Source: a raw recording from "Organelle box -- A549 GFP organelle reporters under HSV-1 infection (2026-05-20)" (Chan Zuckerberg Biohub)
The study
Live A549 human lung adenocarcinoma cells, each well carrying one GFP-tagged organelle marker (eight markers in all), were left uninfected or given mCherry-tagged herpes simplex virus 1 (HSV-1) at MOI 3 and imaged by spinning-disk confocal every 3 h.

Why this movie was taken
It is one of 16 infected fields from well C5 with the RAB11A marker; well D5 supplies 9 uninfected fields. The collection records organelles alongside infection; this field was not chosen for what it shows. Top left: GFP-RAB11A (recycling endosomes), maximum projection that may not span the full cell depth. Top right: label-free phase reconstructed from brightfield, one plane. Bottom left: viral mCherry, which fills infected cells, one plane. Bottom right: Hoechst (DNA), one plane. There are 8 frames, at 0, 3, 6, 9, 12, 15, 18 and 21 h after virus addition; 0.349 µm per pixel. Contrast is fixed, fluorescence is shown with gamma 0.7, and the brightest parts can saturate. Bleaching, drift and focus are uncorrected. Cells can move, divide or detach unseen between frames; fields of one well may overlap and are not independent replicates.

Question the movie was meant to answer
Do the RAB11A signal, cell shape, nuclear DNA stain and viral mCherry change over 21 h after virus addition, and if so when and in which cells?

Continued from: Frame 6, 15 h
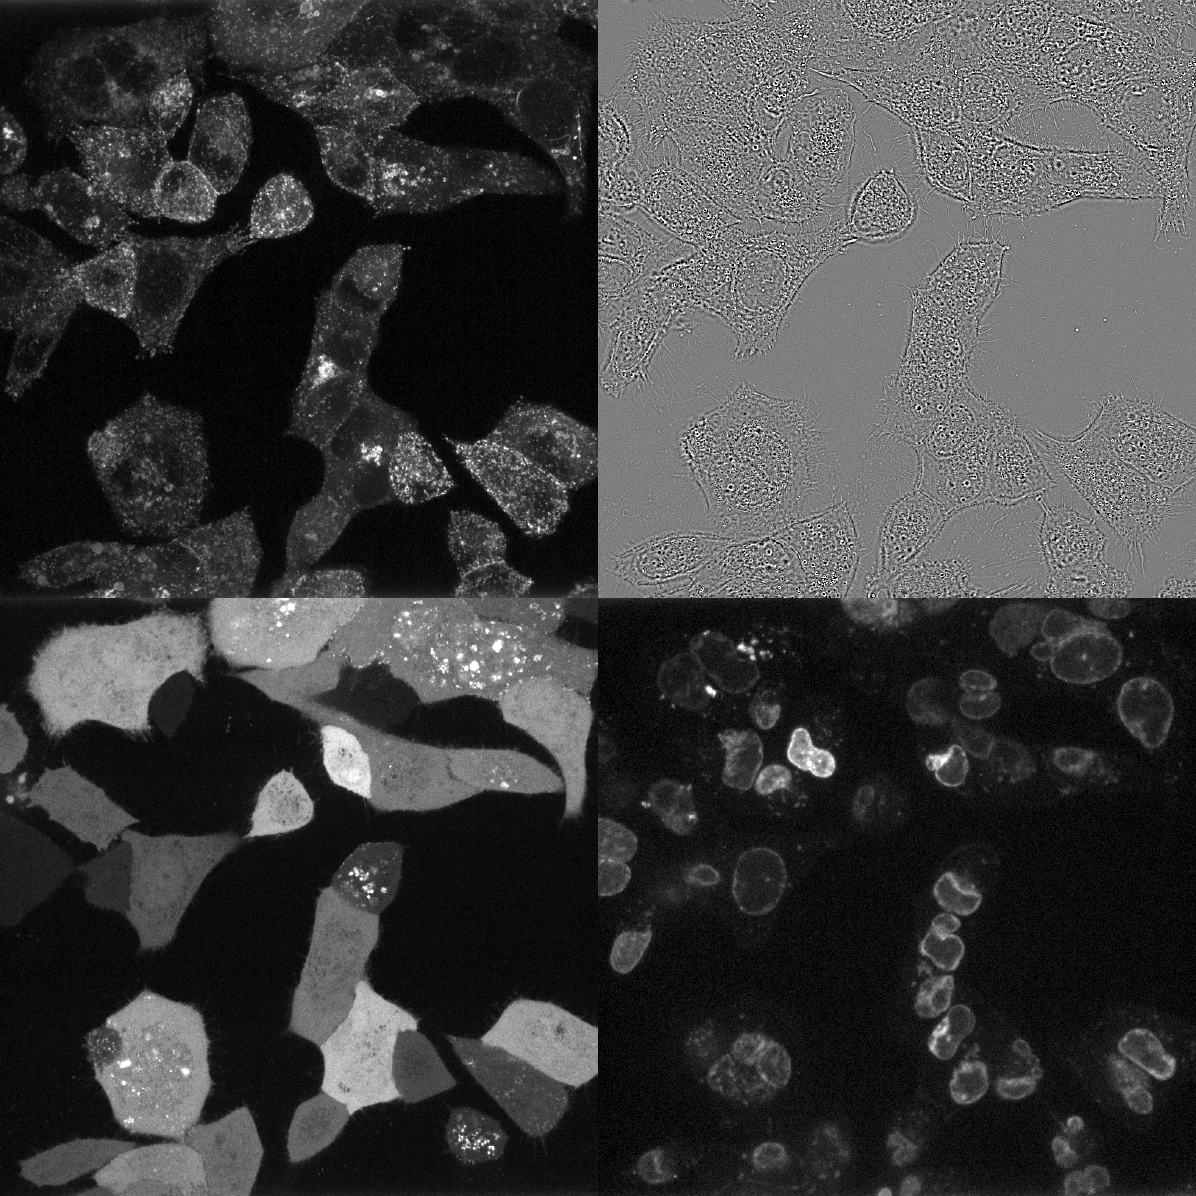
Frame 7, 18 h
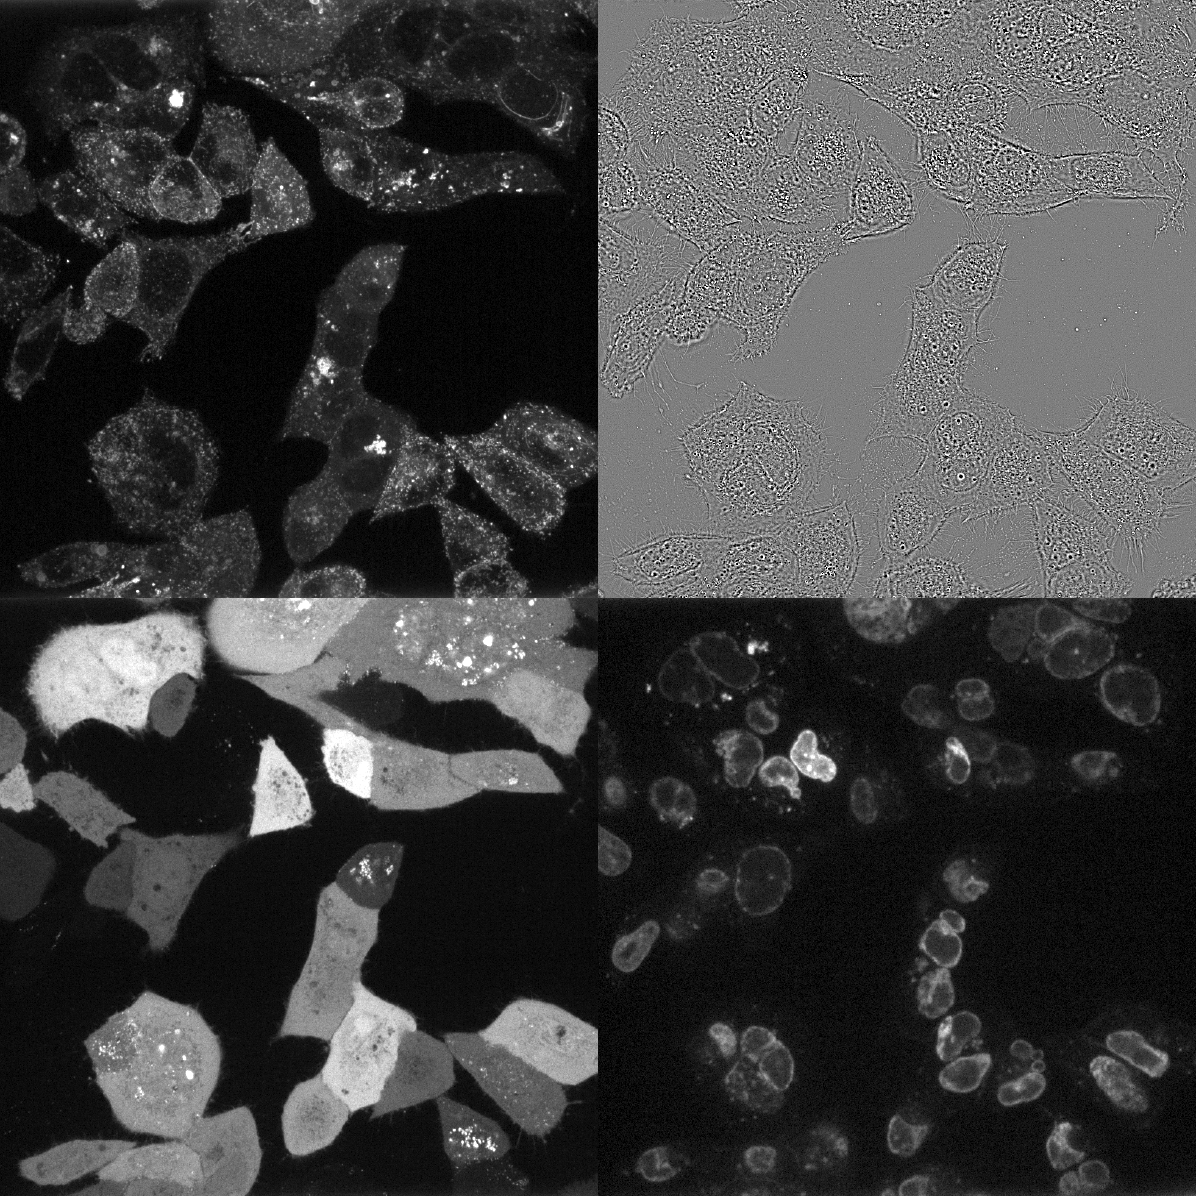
Late HSV-1 infection is reshaping cells without visibly destroying the sheet. mCherry keeps climbing in the upper-left cell, which is now brighter over one of its two Hoechst-rimmed, dim-centred nuclei than in its cytoplasm. Reporter entering that nucleus could explain this, as could organelles displacing it from the cytoplasm in this plane. The triangular early leader stays on its plateau and its nucleus reaches about 440 µm², so infection there still changes the nucleus after the reporter has levelled off.

RAB11A has condensed into a new, very bright compact body in the small cell tucked into the upper-left cell's notch. That cell's mCherry is still far dimmer than its neighbour's, so strong condensation does not require a high reporter level. The cluster in the bright cell below the elongated one is tighter, and the curved RAB11A lines at far upper right have extended into a rim round much of the nucleus. These changes could reflect endosomes gathering at assembly sites or general compartment collapse.

The formerly rounded cell extends into a sharp triangle, and the far-right cell withdraws its long process, so adhesion remains dynamic. The small puncta-bearing cell at the lower-left cell's edge has moved closer to its host's mCherry level, but a clear step still separates them, so they have not freely mixed contents.

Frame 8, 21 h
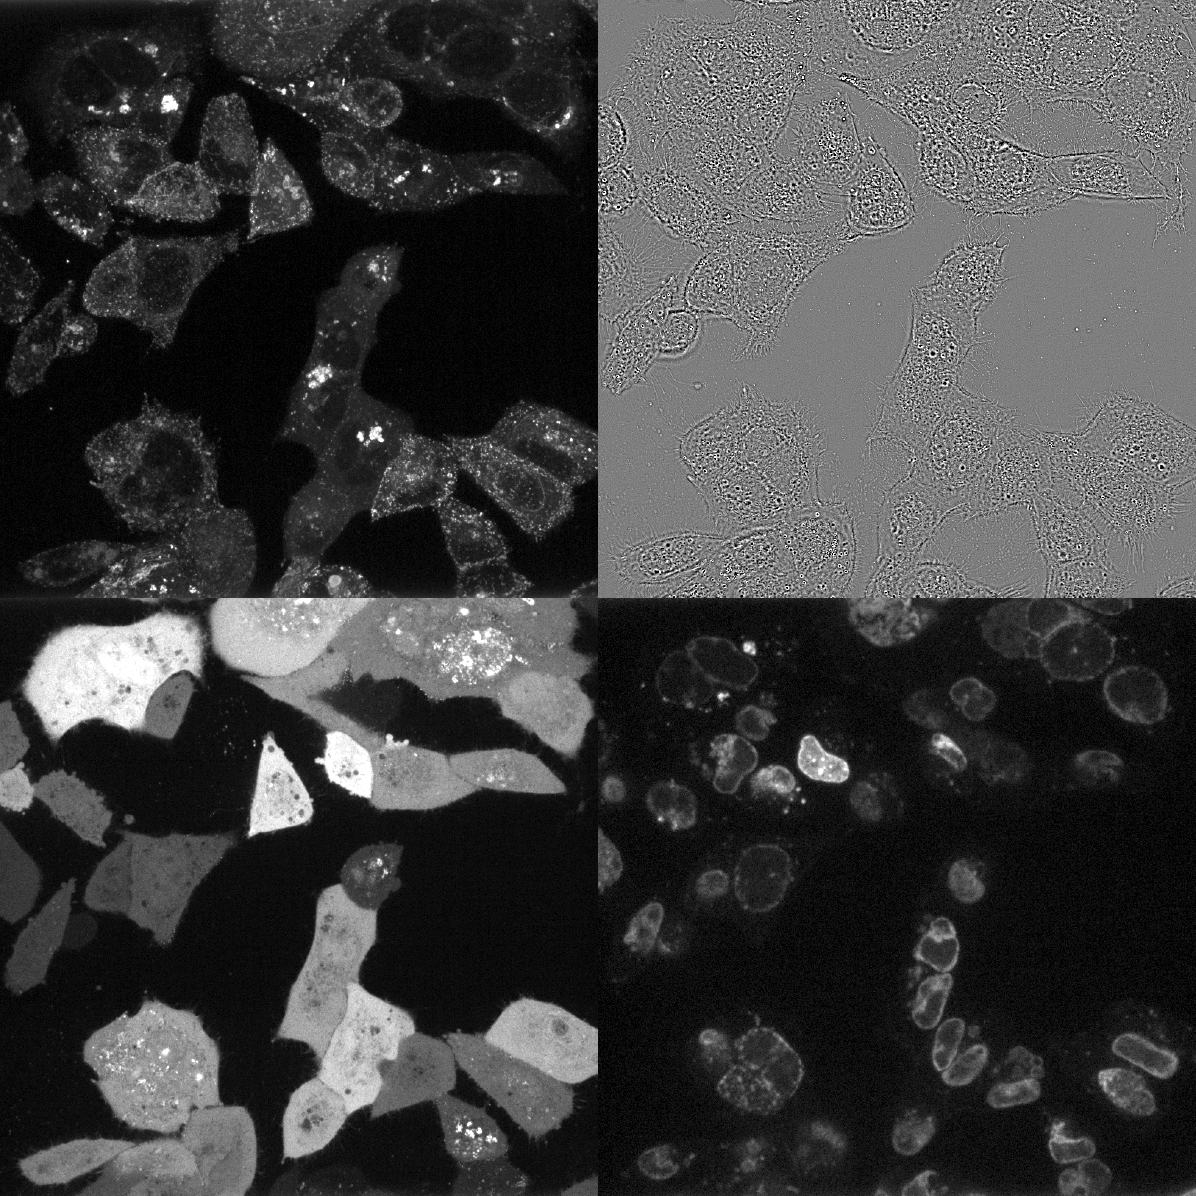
HSV-1 infection is still recruiting cells late, while the heavily infected ones show more surface damage. The elongated cell at the far-left edge goes from the limit of detection to clearly mCherry-positive, and its rounded neighbour strengthens from a trace to faintly positive; delayed expression or secondary spread could explain this. Several cells below the upper-left cell, including those with the brightest nuclei, still lack reporter, yet one of them keeps the Hoechst-rimmed nucleus it has had since 12 h and is probably infected.

Blebs now protrude from the brightest small cell and its neighbour, perhaps from weakened cortex or incipient death, and vacuole-like spots enlarge in the bright re-spread triangular cell. The sheet still adheres.

The lower-left cell has almost lost its internal mCherry boundary, with a faint step remaining along part of it. Because the small cell rose steadily toward a host already on a plateau, similar levels could reflect its own expression as well as fusion or overlap. In the broad upper-right region, puncta concentrate over one nucleus, though one plane cannot establish that they are inside it.

The compact RAB11A body persists in the small notch cell, smaller clusters now line the upper-left cell's nuclei, and others appear in the bridging cell, while reporter-negative neighbours remain mostly dispersed. Uninfected cells at this age keep scattered puncta and form no comparable increase in compact bodies, so condensation belongs with infection, though unevenly from cell to cell.

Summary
RAB11A directs recycling endosomes that return cargo to the plasma membrane; HSV-1 replicates DNA in the nucleus and, from other work, takes its envelope from recycling endocytic membranes (PMC8262985). At 0 h the A549 sheet was spread, with scattered RAB11A puncta and no viral mCherry. By 3 h edge cells were contracting and one, the bridging cell, was faintly mCherry-positive. At 6 h a minority expressed mCherry, and the triangular cell's Hoechst pattern became a rim with a cross-band, probably chromatin displaced by replication compartments. Expression covered over half the sheet by 9 h and about 90% by 21 h, while the triangular cell levelled off from 12 h. By 12 h its cross-band had gone, and its nucleus enlarged from about 270 µm² at 9 h to 440 µm² at 18 h. Between 9 and 12 h the upper-left pair of cells probably fused. From 12 to 21 h RAB11A condensed beside nuclei in several mCherry-positive cells. Some rounded cells re-spread. Blebs appeared at 21 h, but most of the sheet stayed attached.

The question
Yes, all four readouts change, and the uninfected fields make infection the likely cause of most of it. mCherry is absent at 0 h, detectable in one cell at 3 h, in a minority at 6 h and widespread from 9 h. Nuclear rims appear at 6 h in the triangular cell and a broad upper-right cell, then in other positive cells and, from 12 h, in one cell that never shows reporter, so mCherry undercounts infection. Three uninfected fields show no comparable spread of rims; their Hoechst also dims, so general dimming is not specific to infection. Cell cover falls from 77 to 56% here, mostly by 9 h, while it rises to 96-100% in those fields. Within this field, contraction does not track reporter cell by cell. Juxtanuclear RAB11A also appears at 3 h, but large bright clusters emerge by 15-21 h in the elongated cell, the cell below and the small cell in the upper-left cell's notch. Compact RAB11A bodies end up more numerous in three infected fields than in three uninfected ones, where they decline. The bright re-spread triangular cell stays largely dispersed and the small notch cell condenses while dim, so clustering does not simply track reporter level. One infected and one uninfected well were compared, so well effects remain possible.

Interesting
1. Where RAB11A clusters form, scattered puncta thin: in the elongated cell and the cell below, their density falls by about half between 12 and 21 h as the brightest spots take a larger share of the signal. Existing endosomes may be gathering near assembly sites, or the compartment may be collapsing. Clustering is clear; its meaning is uncertain. Staining capsids and envelope glycoproteins, measuring transferrin recycling and blocking late infection could separate these.

2. The upper-left pair goes from a sharp mCherry step at 9 h to one even level around two adjoining nuclei at 12 h, and the elongated cell forms from two cells between 6 and 9 h with an even signal. Local virus-driven fusion is plausible, with moderate confidence: matching independent expression is not excluded, and sharp reporter steps persist elsewhere. The lower-left cell is weaker evidence, because its small neighbour approached its level gradually over 9 h. Mixed-colour cells, a membrane dye and fusion-defective virus would test it.

3. Bright mCherry puncta arise in two ways. In the bridging cell a faint diffuse signal at 3 h precedes puncta at 6 h; in the lower-right cell and the small lower-left cell puncta appear at 12 h with little diffuse signal, which rises afterwards. These could be aggregates, concentrated viral product or, in the second case, internalised material. The pattern is firm, its identity unknown. Lysosome and capsid markers, plus blocking viral gene expression, would distinguish them.

